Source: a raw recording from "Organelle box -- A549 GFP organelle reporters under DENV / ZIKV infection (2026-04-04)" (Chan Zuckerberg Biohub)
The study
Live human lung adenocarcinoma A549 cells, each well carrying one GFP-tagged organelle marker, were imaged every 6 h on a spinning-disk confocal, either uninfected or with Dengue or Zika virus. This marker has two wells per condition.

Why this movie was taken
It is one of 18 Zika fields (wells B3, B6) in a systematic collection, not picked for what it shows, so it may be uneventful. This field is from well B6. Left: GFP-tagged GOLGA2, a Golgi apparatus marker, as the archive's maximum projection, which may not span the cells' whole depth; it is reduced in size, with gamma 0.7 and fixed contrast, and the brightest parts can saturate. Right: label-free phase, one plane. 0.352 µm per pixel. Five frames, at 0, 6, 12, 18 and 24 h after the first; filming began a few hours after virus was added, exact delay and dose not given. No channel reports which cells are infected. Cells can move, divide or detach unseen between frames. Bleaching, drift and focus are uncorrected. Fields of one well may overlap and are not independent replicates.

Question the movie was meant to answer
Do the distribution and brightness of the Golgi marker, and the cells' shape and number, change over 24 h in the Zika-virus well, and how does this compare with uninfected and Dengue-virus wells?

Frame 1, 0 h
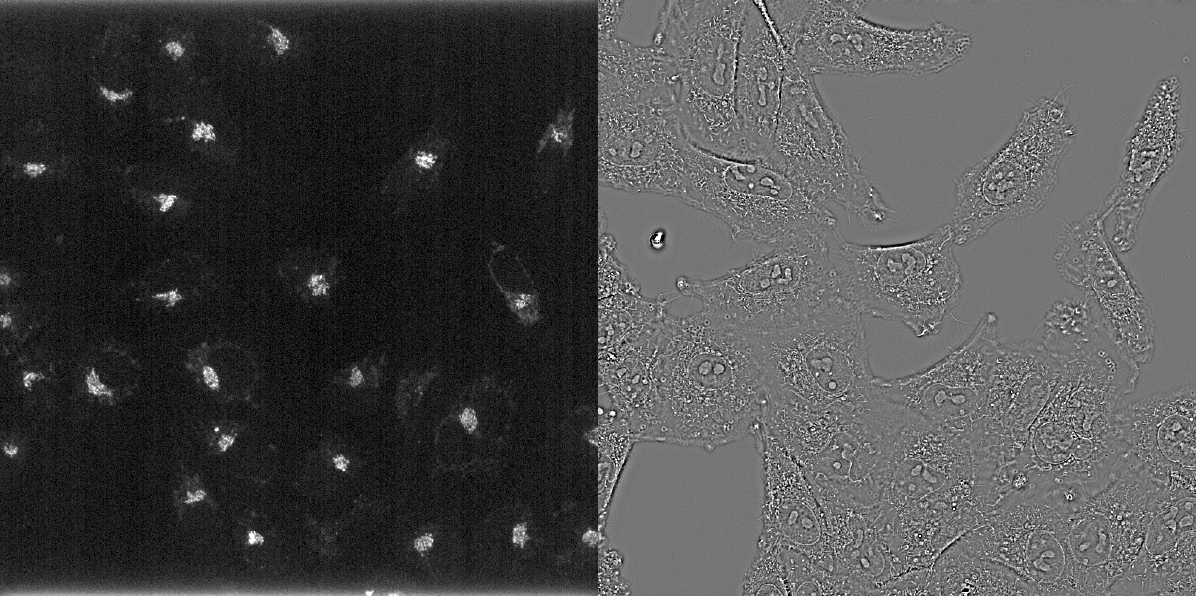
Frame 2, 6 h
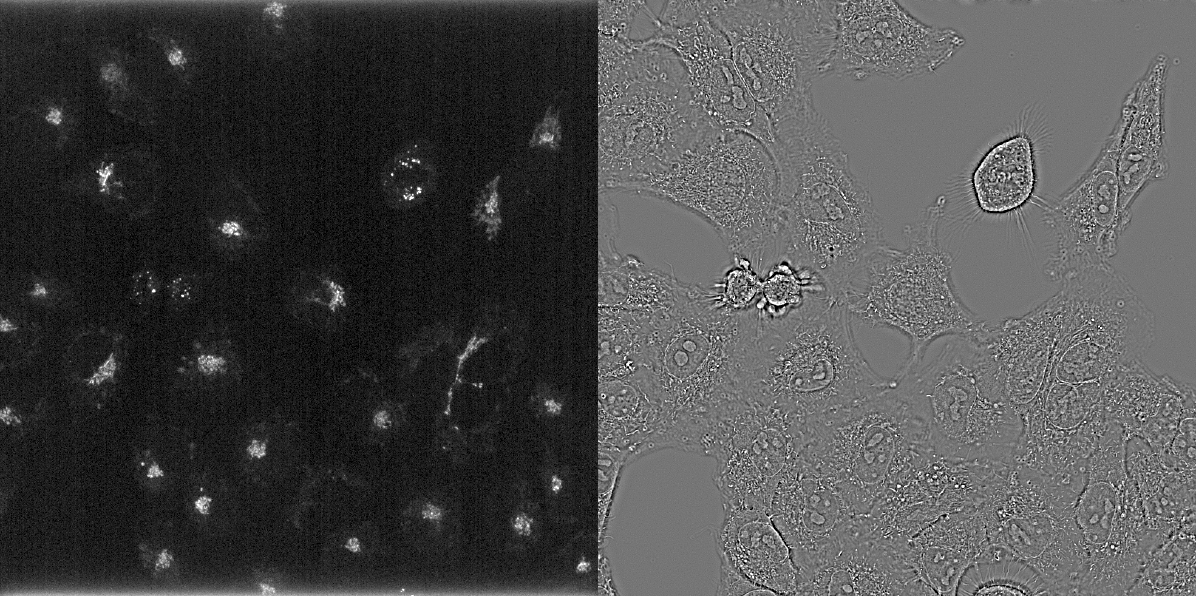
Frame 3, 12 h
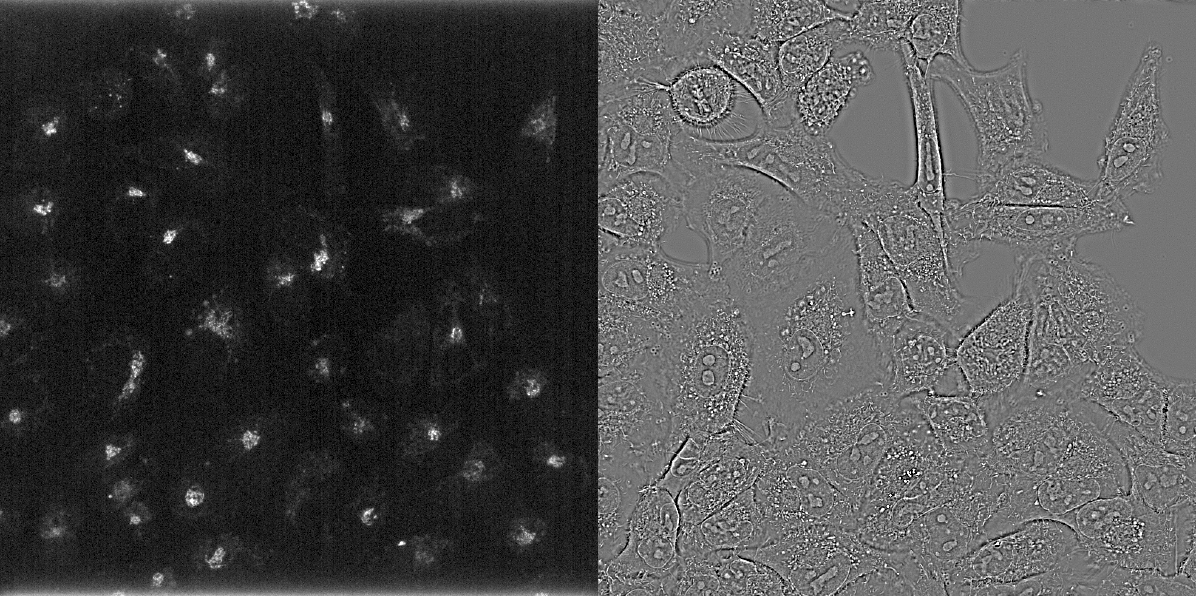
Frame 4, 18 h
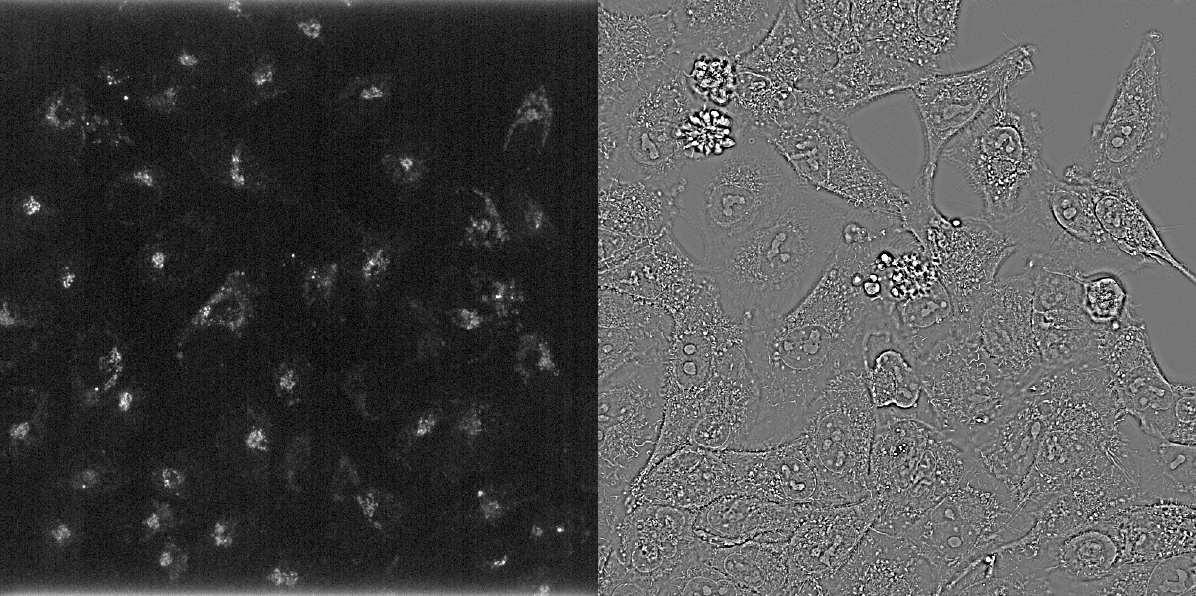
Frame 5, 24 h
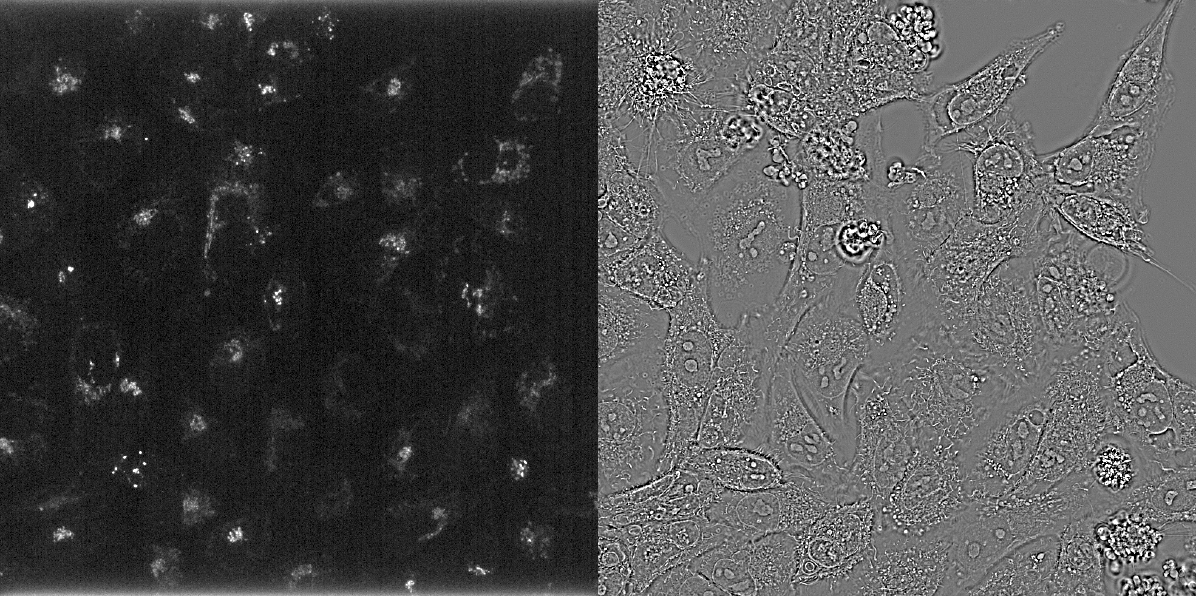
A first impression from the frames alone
GOLGA2 encloses a finely granular zone beside the nucleus, once with a central spot. Seen: separate GOLGA2 elements border a patch of cytoplasm beside the nucleus rather than the nucleus itself, and one edge cell has a spot in the middle of the ring. Established from work already cited in the notes: Zika can build a juxtanuclear viroplasm with Golgi on its surface. Inference: these zones could be viroplasms, and the central spot might be a centrosome-linked Golgi remnant, which would suggest the zone forms around the microtubule centre. The alternative is mechanical: the mid-field cell moved clearly between 18 and 24 h and its straight strand trails along the direction of movement, so migration could draw out the ribbon.

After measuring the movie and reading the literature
Golgi wraps a viral-factory-like patch in Zika wells
In late frames of the three Zika-well movies checked, 13 of 73 spread Golgi objects formed a ring or arch around a patch beside the nucleus, against 0 of 67 in two uninfected movies; the arrangement matches a published Zika replication compartment, but no viral marker was imaged here.

What cannot be tested here comes first. No channel shows virus, ER or centrosome, so a viroplasm is an inference, and I did not measure whether equally motile uninfected cells form rings.

The observation holds for two of the three named cells. The mid-field cell has a GOLGA2 loop beside its nucleus at 18 h and, in very probably the same cell, a three-sided arch at 24 h. An edge cell at 24 h has a closed ring with one central spot, in one frame. The third is weak. The nuclei lie beside the rings, so these are not nuclear outlines.

It is not confined to this field. In shuffled scoring at 18-24 h, 13 of 73 spread Golgi objects in three Zika movies were rings or arches, against 2 of 24 in a Dengue movie and 0 of 67 in two uninfected movies. Leaving out the discovery movie gives 9 of 37. Early frames gave 0 of 71 in Zika. Against this, one rounded uninfected cell at 6 h had a clear ring, the 24 h comparison alone is not significant (5/38 vs 0/34, p=0.056), and an automatic hole count did not separate conditions. Objects are not independent and I had seen many fields beforehand.

The enclosed zones are smoother in phase than other Golgi centres: median ratio 0.78 in 15 rings, 0.98 in uninfected objects, though phase was visible while scoring. The GFP is a maximum projection, so a ring may be a shell or cup, and the spot may sit above the zone.

Migration may explain the straight strand in the mid-field cell. It is not required for a ring: one cell in the other Zika well, recognised by its nucleolus, kept a ring around a discrete body beside the nucleus at 12, 18 and 24 h, with under 2 µm shift over the last interval.

The best explanation is the Zika replication compartment. PMC8699624 showed in fixed SNB19 cells a toroid beside the nucleus, organised around the centrosome, with GM130, the same protein, on its surface and/or at its core. PMC13517270 repeats it. The ring, the central Golgi and the link to the microtubule centre are thus in print. What is left is modest: living A549 cells, a time course, a label-free correlate, and two Dengue-well objects. Staining dsRNA, envelope and gamma-tubulin would settle identity. No paper comes with the record.

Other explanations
1. Migration draws out the ribbon: about 10% for rings in general. For: the mid-field cell probably moved 35 µm and its straight strand runs along the cell edge, so the strand may be mechanical. Against: the ZIKV_6 ring cell shows a ring at 3 of 3 frames (12, 18, 24 h) with ring-centre shift under 2 µm from 18 to 24 h. The decisive test, equally motile uninfected cells, was not run.
2. Rounding, mitosis or stress rearranges the Golgi: about 10%. For: 1 rounded uninfected cell at 6 h has a clear ring; dying cells are common in Zika fields, and the ZIKV_6 ring cell is contracting at 24 h. Against: that cell was spread with a ring at 12 and 18 h; most ringed cells are spread.
3. Outline of a nucleus or lobe: under 5% for the main cells, where the nucleus lies beside the ring; cases 148 and 163 are less certain, and the contrast survives their removal (7/35 vs 0/67).
4. Projection or display: GFP is a maximum projection and phase one plane, so a ring may be the outline of a shell, a cup or elements at different heights, and the central spot may lie above or below the zone rather than at its core. Projection tends to fill holes, so it is unlikely to create an empty centre; gamma, saturation or noise alone: under 2%.
5. Well effects: not excluded with two wells per condition.

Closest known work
PMC8699624 (opened) is nearest: same virus, same Golgi protein (GM130=GOLGA2), same geometry: juxtanuclear toroidal viroplasm with Golgi on its surface and/or at its core with the centrosome; Fig. 3g' caption marks both. DENV toroids mature at 48 h. Differs: SNB19, fixed, with viral markers; its live imaging is EB3, not Golgi.
PMC13517270 (opened): repeats GM130 at surface and/or core; NS3 alone does it less efficiently.
PMC8648732 (opened): GM130 dispersal with DENV/ZIKV at 48 h in Vero, BHK-21, C6/36; no ring in the passages read.
PMC5915449 (opened): perinuclear ZIKV factories in Vero 76 from 12 h, DENV-2 evenly spread; no Golgi ring in the passages read.
PMC10754076 (opened; abstract): live imaging of ER converging into flavivirus compartments.
Left as new: A549, living cells, time course and a label-free correlate of the zone.

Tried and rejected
Automatic hole detection found the closed edge ring and the 18 h loop, but missed the open 24 h arch and returned large holes in uninfected cells (a binucleate cell has GOLGA2 round its nuclei); it did not separate conditions. Phase-correlation drift gave implausible shifts and was not used. The first overlay had an integer wrap fault and was redrawn. Scoring limits: I had seen the late main, ZIKV_1 and uninfected fields before scoring; ZIKV_6 and Dengue late fields were viewed only at or after unblinding; categories were by eye; 12 h frames were not scored. Not run: cell speed in uninfected wells.

